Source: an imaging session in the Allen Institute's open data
# Scattered cells at the top of visual cortex report fast gratings, mainly when the mouse is still

When stripes raced across the screen in front of this mouse, the upper layers of its primary visual cortex became quieter. About two thirds of nearly 2,800 neurons lowered their activity, and about one in nine raised it.

The strongly excited cells lay in two tiers. The lower tier behaved as visual cortex is expected to: its cells answered promptly, most to one orientation, and more strongly when the mouse ran. The upper tier, just under layer 1, differed on each count. Its cells waited a third of a second, about half of them answered to motion in any direction, and together they lost about 70% of their response during running. Two groups separated by little more than a tenth of a millimetre thus gave different accounts of the same scene, and the balance between them shifted when the animal moved.

## The tissue and the experiment

Layer 2/3 of primary visual cortex receives visual signals from layer 4 and the thalamus and passes them to other cortical areas. Above it lies layer 1, which holds the dendritic tufts of the cells below, long-range axons, and a scattering of neurons that are almost all inhibitory. Layer 2/3 is not uniform. Its excitatory cells form three overlapping molecular sublayers (a spatial gene-expression preprint, PMC10769288), and their visual responsiveness grows with depth (O'Herron and colleagues, 2020).

In this six-month-old female mouse, excitatory and inhibitory neurons alike carried a fast calcium indicator, jGCaMP8s, tethered to ribosomes to keep it in the cell body. Eight planes, from 36 to 318 µm deep, were imaged about 11 times a second in a column 400 µm wide. They held 2,792 cell bodies after likely duplicates were removed. Judging by depth and cell density, the top plane lay in layer 1, the 75 µm plane grazed the top of layer 2, and the deepest may reach layer 4. Activity is given as the percentage change in fluorescence, ΔF/F, which is only roughly comparable across depths.

The mouse had no task. For an hour it watched two-second drifting gratings in eight directions, separated by one second of grey. Two blocks varied contrast from 5 to 80% at a drift rate of 1 Hz. Two varied drift rate from 1 to 15 Hz, or 25 to 375 degrees per second, at 80% contrast. "Fast" below means 8 or 15 Hz. Six minutes of plain grey divided the session. The mouse ran 19% of the time, typically at 7 cm/s; results are for the still mouse unless running is named. Times refer to the gratings' actual appearance, which both the display's frame clock and the neurons place one second before the logged time.

## 1. Fast motion turns most of the column down

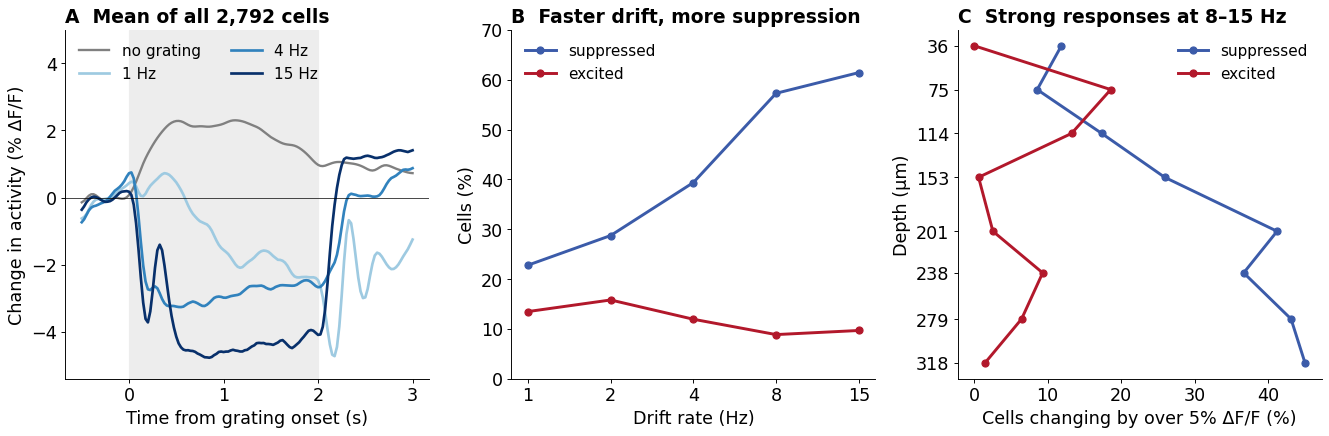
Fast gratings suppressed 68% of cells and excited 11%, averaging over directions and comparing with the grey just before. The mean activity of the whole population fell by 4.1% ΔF/F, the same in two blocks half an hour apart. Suppression grew with drift rate, from 23% of cells at 1 Hz to 61% at 15 Hz (panel B, where each rate is judged on its own trials). At 1 Hz it also grew with contrast, from 3% of cells to nearly a quarter.

The strongly suppressed cells, those falling by more than 5% ΔF/F, were halfway down within 0.16 s. They made up 9% of cells at 75 µm and 37–45% at 201 µm and below (panel C). The cells that were most active on a grey screen tended to lose the most (rank correlation 0.54).

The baseline matters here, because activity overshot in the gaps after fast gratings. Measured from the long grey period, the mean fall was only 2.6% ΔF/F, yet 64% of cells were still suppressed. Nor was the fall simply borrowed from surrounding tissue: with the whole background signal subtracted, suppressed cells still outnumbered excited ones by 50% to 14%. The rise on the few trials with no grating (panel A) looks like a response to omission but is probably recovery. It appeared mainly after slow gratings, which left activity low.

This was nonetheless a working visual cortex. At least 680 cells responded well to a slow grating moving in their preferred direction, and the population identified that direction on 99% of held-out trials. Of those cells, 158 were strongly suppressed by fast gratings.

The probable mechanism is inhibition that is less selective than excitation. A fast grating would recruit interneurons broadly while exciting only the few cells tuned to it. A detailed model of this cortex splits layer 2/3 into depolarised and hyperpolarised cells through such competition (Galván Fraile and colleagues, 2024). A withdrawal of thalamic drive could also contribute, and calcium signals cannot tell the two apart.

## 2. The excited cells form two tiers with different codes

Cells that rose by more than 5% ΔF/F to fast gratings were scattered through the planes at 75 and 114 µm, where they numbered 84 of 578, or 15%. They nearly vanished at 153 and 201 µm (15 of 969) and reappeared at 238 and 279 µm. I call the upper 84 "border cells", for their position near the boundary of layers 1 and 2. The 92 lying below them, mostly at 238–279 µm, are "deep cells".

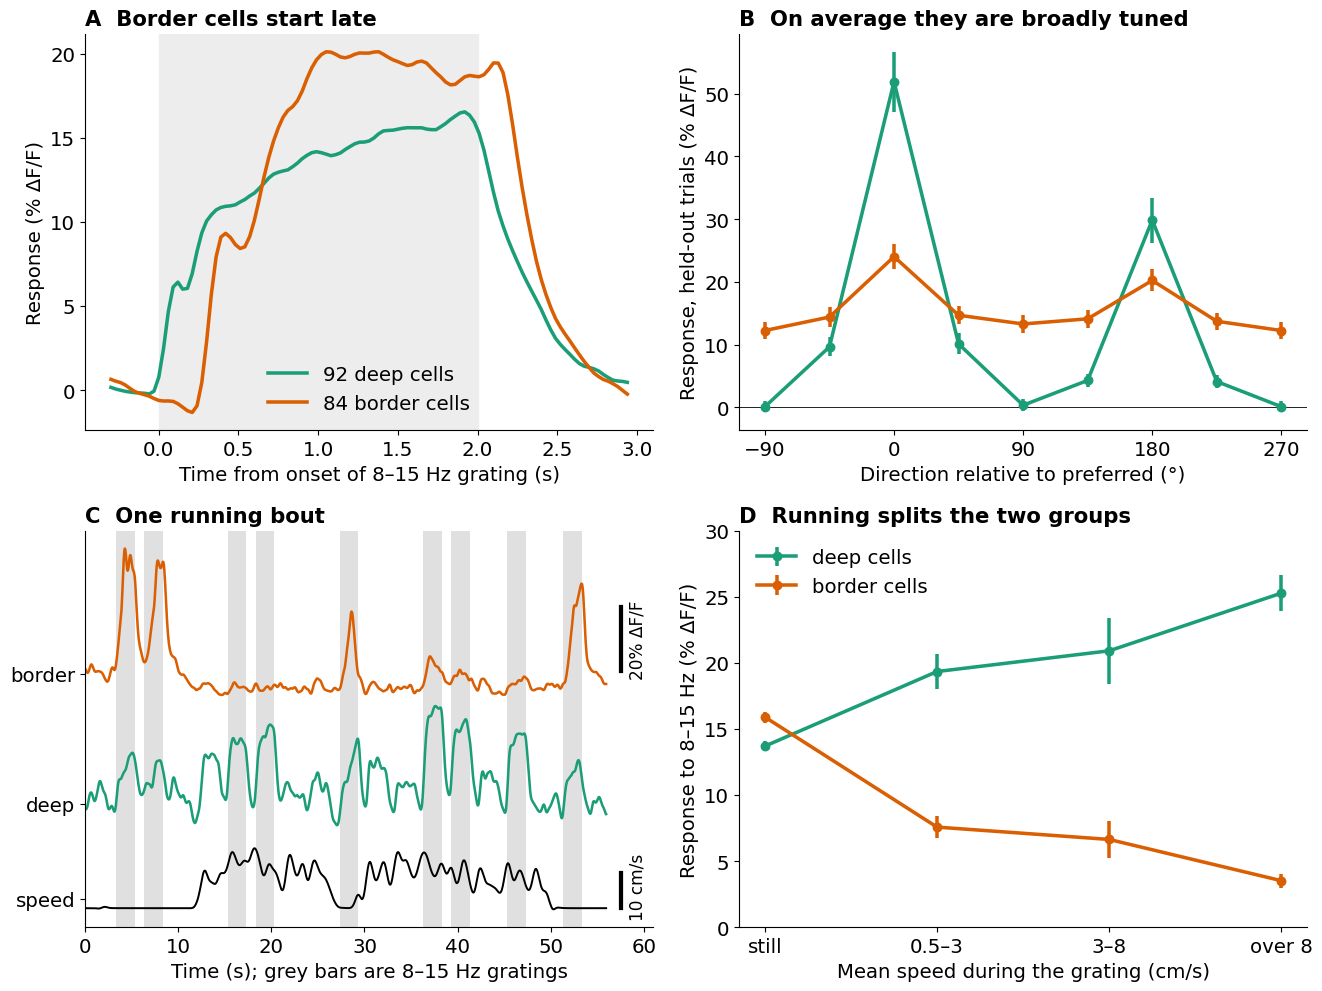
Deep cells were sharply tuned. On held-out trials they averaged 52% ΔF/F to their preferred direction and nothing at right angles to it. Border cells averaged 24% and 13% (panel B). In the whole column, 48 strongly excited cells answered all eight directions with more than a quarter of their best response. Of these, 45 lay in the two border planes, which held only a fifth of all cells.

That is still only about half of the border cells. Another quarter were clearly selective, giving less than a third of their preferred response at right angles. The deep group identified a fast grating's direction on 99% of held-out trials and the border group on 50%, against a chance level of 12.5%. Most border errors confused opposite directions, however, and the group identified the stripes' orientation on 83–92% of trials, where chance is 25%.

What border cells shared was a preference for fast gratings. Their mean response climbed from about zero at 1 Hz to 7% ΔF/F at 4 Hz and 17% at 15 Hz, with no decline at the fastest rate tested. All the gratings had the same stripe width, so a preference for speed cannot be separated from a preference for flicker.

They were also late, whether broadly tuned or selective. Deep cells reached a quarter of their plateau in 0.07 s and border cells in 0.33 s, with the same values in both blocks (panel A). Border cells are not simply sluggish, since their small response to a 1 Hz grating began at about 0.12 s. With fast gratings they stayed silent through a dip that swept the population at about 0.2 s, and rose as the column briefly rebounded. An early wave of inhibition may hold them back.

The two tiers were scanned in paired planes, so one might have been an optical ghost of the other. Their cells did not match in position, however, and they differed in timing and tuning. Every border cell also brightened in its uncorrected fluorescence while its surroundings barely changed.

So much broad tuning is unexpected, because superficial cells have been reported to be more orientation-selective than deeper ones, in anaesthetised mice (O'Herron and colleagues, 2020). Ordinary tuned cells were indeed present in the same planes. My guess is that border cells belong to the uppermost excitatory type and pool many differently tuned inputs. They could instead be interneurons, which are often broadly tuned, or a mixture; nothing in this recording identifies them.

## 3. Running strengthens the deep tier and weakens the border tier

When the mouse ran faster than 3 cm/s, the deep cells' response to matched fast gratings rose from 14.5 to 23.9% ΔF/F. This is the familiar gain of locomotion (Niell and Stryker, 2010). The border cells' response fell from 15.8 to 4.7%, and 90% of them shared in the fall. The broadly tuned ones lost about four fifths of their response and the rest about a third. The comparison rests on 26 running trials from 11 separate episodes, but it held in each block for cells picked from the other.

The switch was quick. In the bout shown above (panel C), border cells all but ignored gratings while the mouse ran, answered one that arrived during a brief pause, and went quiet again. Their response was halved on trials averaging 0.5–3 cm/s, most of which caught the start or end of a run, and speeds above 8 cm/s removed about four fifths of it (panel D).

Movement of the brain out of focus is an unlikely cause. In the same two planes, 83 ordinary tuned cells increased their response to slow gratings by 42% during running, and the border cells' own resting brightness fell by less than a tenth. Nor did border cells need a long, drowsy rest. They responded slightly more within ten seconds of a movement (19% ΔF/F) than after more than thirty seconds of stillness (16%).

Excitation by visual motion combined with suppression by self-motion is what a detector of externally caused motion would need. Layer 2/3 neurons with opposing visual and motor inputs are known and have been read as signalling prediction errors (Jordan and Keller, 2020). Others explain such signals by ordinary tuning combined with running gain (Muzzu and Saleem, 2021). A uniform gain cannot explain opposite changes in the two tiers' responses to the same gratings, but this session does not demonstrate prediction either. The gratings were never coupled to the wheel, and running reduced the border response in every direction, including ones that forward movement would not produce. The simplest reading is a gate controlled by behavioural state.

## 4. Layer 1 mirrors the border cells

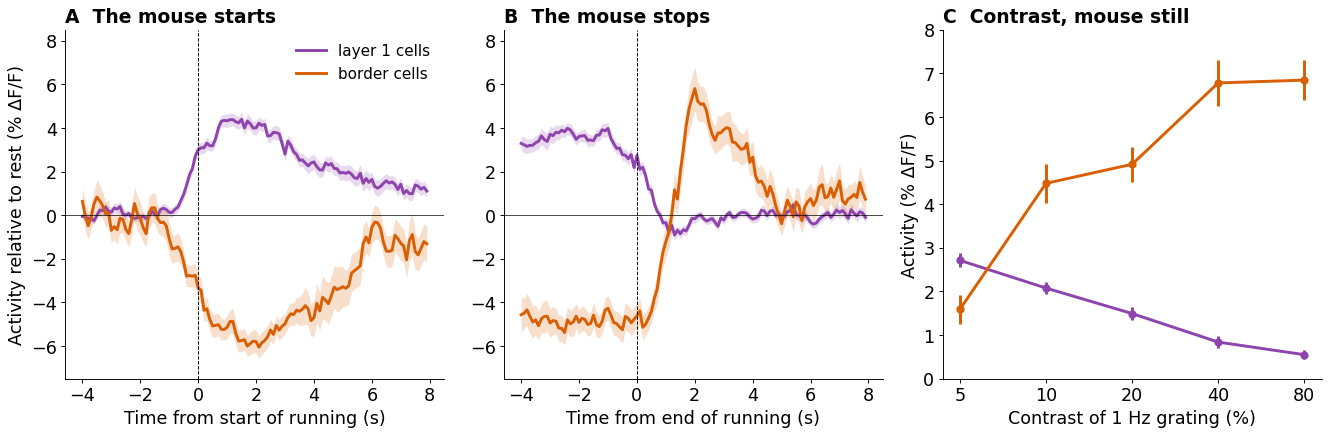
The presumed inhibitory cells of layer 1 favoured the opposite conditions. On a grey screen, running raised their mean activity from 2.2 to 5.8% ΔF/F, exciting 31 of 59 and suppressing 9. The column as a whole was evenly divided, with 30% excited and 27% suppressed.

Gratings turned layer 1 down. Its activity fell steadily as contrast rose (panel C): 27 cells were more active at low contrast than at high, and only one showed the reverse. None was strongly excited by fast gratings. Many of these cells were faint and some may not be neurons, but the pattern held among the 24 with clear signals, of which 17 rose with running and 19 fell with fast gratings. VIP interneurons are known to combine activation by running with suppression by high contrast (Millman and colleagues, 2020), though the types present here are unknown.

Border cells grew more active with contrast over the same range. Slow gratings drove them more in these blocks than when mixed with fast ones, which may reflect adaptation.

The two populations also moved oppositely around running bouts, after allowing for the gratings. Across 76 starts, layer 1 rose and border cells fell, both beginning before the wheel reached 1 cm/s (panel A). When the mouse stopped, layer 1 settled within about a second. Border cells then overshot, peaking two seconds after the stop (panel B). They exceeded their resting level after 82% of 72 stops, by 4.3% ΔF/F on average, against about 1% for the whole column. The overshoot was as large after the ten stops on a plain grey screen, so it needed no grating.

Layer 1 interneurons can impose prolonged inhibition on the dendrites of pyramidal cells (Abs and colleagues, 2018, in auditory cortex). They are therefore natural candidates for the gate, with the overshoot as a rebound on release. Three observations keep this a guess. Border cells began falling no later than layer 1 began rising. At rest, the running-activated layer 1 cells did not predict the border response from trial to trial (correlation −0.06). And strong slow gratings suppressed layer 1 as fully as fast ones did, so release from layer 1 cannot explain the preference for speed. Both populations might instead follow a common arousal signal.

## 5. Border cells remain a group with nothing to see

During three and a half minutes of stillness in front of the grey screen, border cells fluctuated weakly together. Pairs more than 30 µm apart had a mean correlation of 0.096, against 0.047 between border cells and other cells in the same planes. Random groups of neighbours with similar signal quality averaged 0.042, and none of 300 exceeded 0.056. About a third of the excess came from the shared overshoot after running: without the five seconds following each stop, border pairs correlated at 0.076. With the fluctuation common to the whole column also removed, they kept a correlation of 0.054, while mixed pairs fell to 0.016.

Orientation left a much weaker trace in spontaneous activity. Among 887 tuned cells lower in the column, pairs with similar preferences correlated at 0.033 and pairs with near-perpendicular preferences at 0.026, a small difference but beyond chance. Border cells probably share an input, perhaps the same state signal that gates them, or excite one another.

Not everything carried over from vision. Fast gratings drove border cells and suppressed cells in opposite directions, yet on grey the two groups rose and fell together (correlation of group means, +0.36). The stimulus creates their opposition. Likewise, running on grey suppressed only 31% of border cells, hardly more than the column's 27%. The gate shows itself mainly when there is visual drive to block.

## 6. The resting column rings at 3 Hz when a slow grating ends

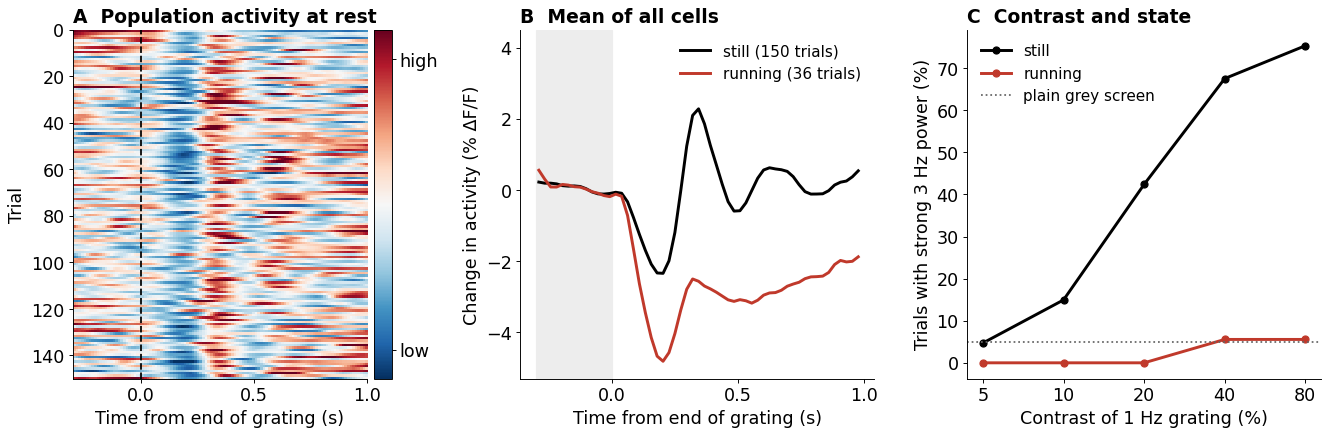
The end of a strong 1 Hz grating set off a damped oscillation. Population activity dipped at 0.19 s, rebounded at 0.35 s, and dipped again at 0.49 and, faintly, 0.79 s, a rhythm of a little over 3 Hz. The first dip and rebound were visible on single trials (panel A) and kept their timing across all four blocks. The rebound lifted 39% of cells and lowered 0.5%, an imbalance that shifts of focus would be unlikely to produce.

Power between 2.5 and 4.5 Hz was nine times its level on a steady grey screen. It passed a threshold that grey reached only 5% of the time on 75% of trials at 80% contrast, on 42% at 20% contrast, and on 5% at the lowest contrast (panel C). The first dip and rebound account for part of this. With them left out, 44% of high-contrast trials still passed. Gratings drifting at 2 Hz left similar ringing.

Running kept the first dip but left only a weak rebound and no ringing, and only 6% of 36 running trials passed the threshold. Fast gratings left no ringing either. After them, activity stepped up within about 0.3 s and stayed up. It was the onset of a 15 Hz grating that produced a single dip and rebound, with nearly the same timing.

Visually evoked 3–5 Hz oscillations are known from intracellular recordings in mouse visual cortex, where they reduce responsiveness (Einstein and colleagues, 2017). They have been tied to the loop between thalamus and cortex (Nestvogel and McCormick, 2022). This may be the same rhythm. An abrupt loss of drive would let thalamic relay cells hyperpolarise and fire rebound bursts, while running would keep them too depolarised to do so. The thalamus was not recorded, so that mechanism is an inference.

## What this column suggests

In this mouse, fast motion lowered a broad background of activity and left two signals standing. A prompt, deeper one specified the orientation and direction of the pattern and grew with running. A late, superficial one indicated that something was changing fast, carried orientation but little about direction, and was largely withheld while the animal itself moved. Stillness also allowed the column to ring after slow stimuli.

These are observations from one column on one day. No pupil or eye measurements were available, so running cannot be separated from the arousal and eye movements that accompany it. Two experiments would settle the most: identifying the border cells by their gene expression, and silencing layer 1 during running to see whether their response returns.

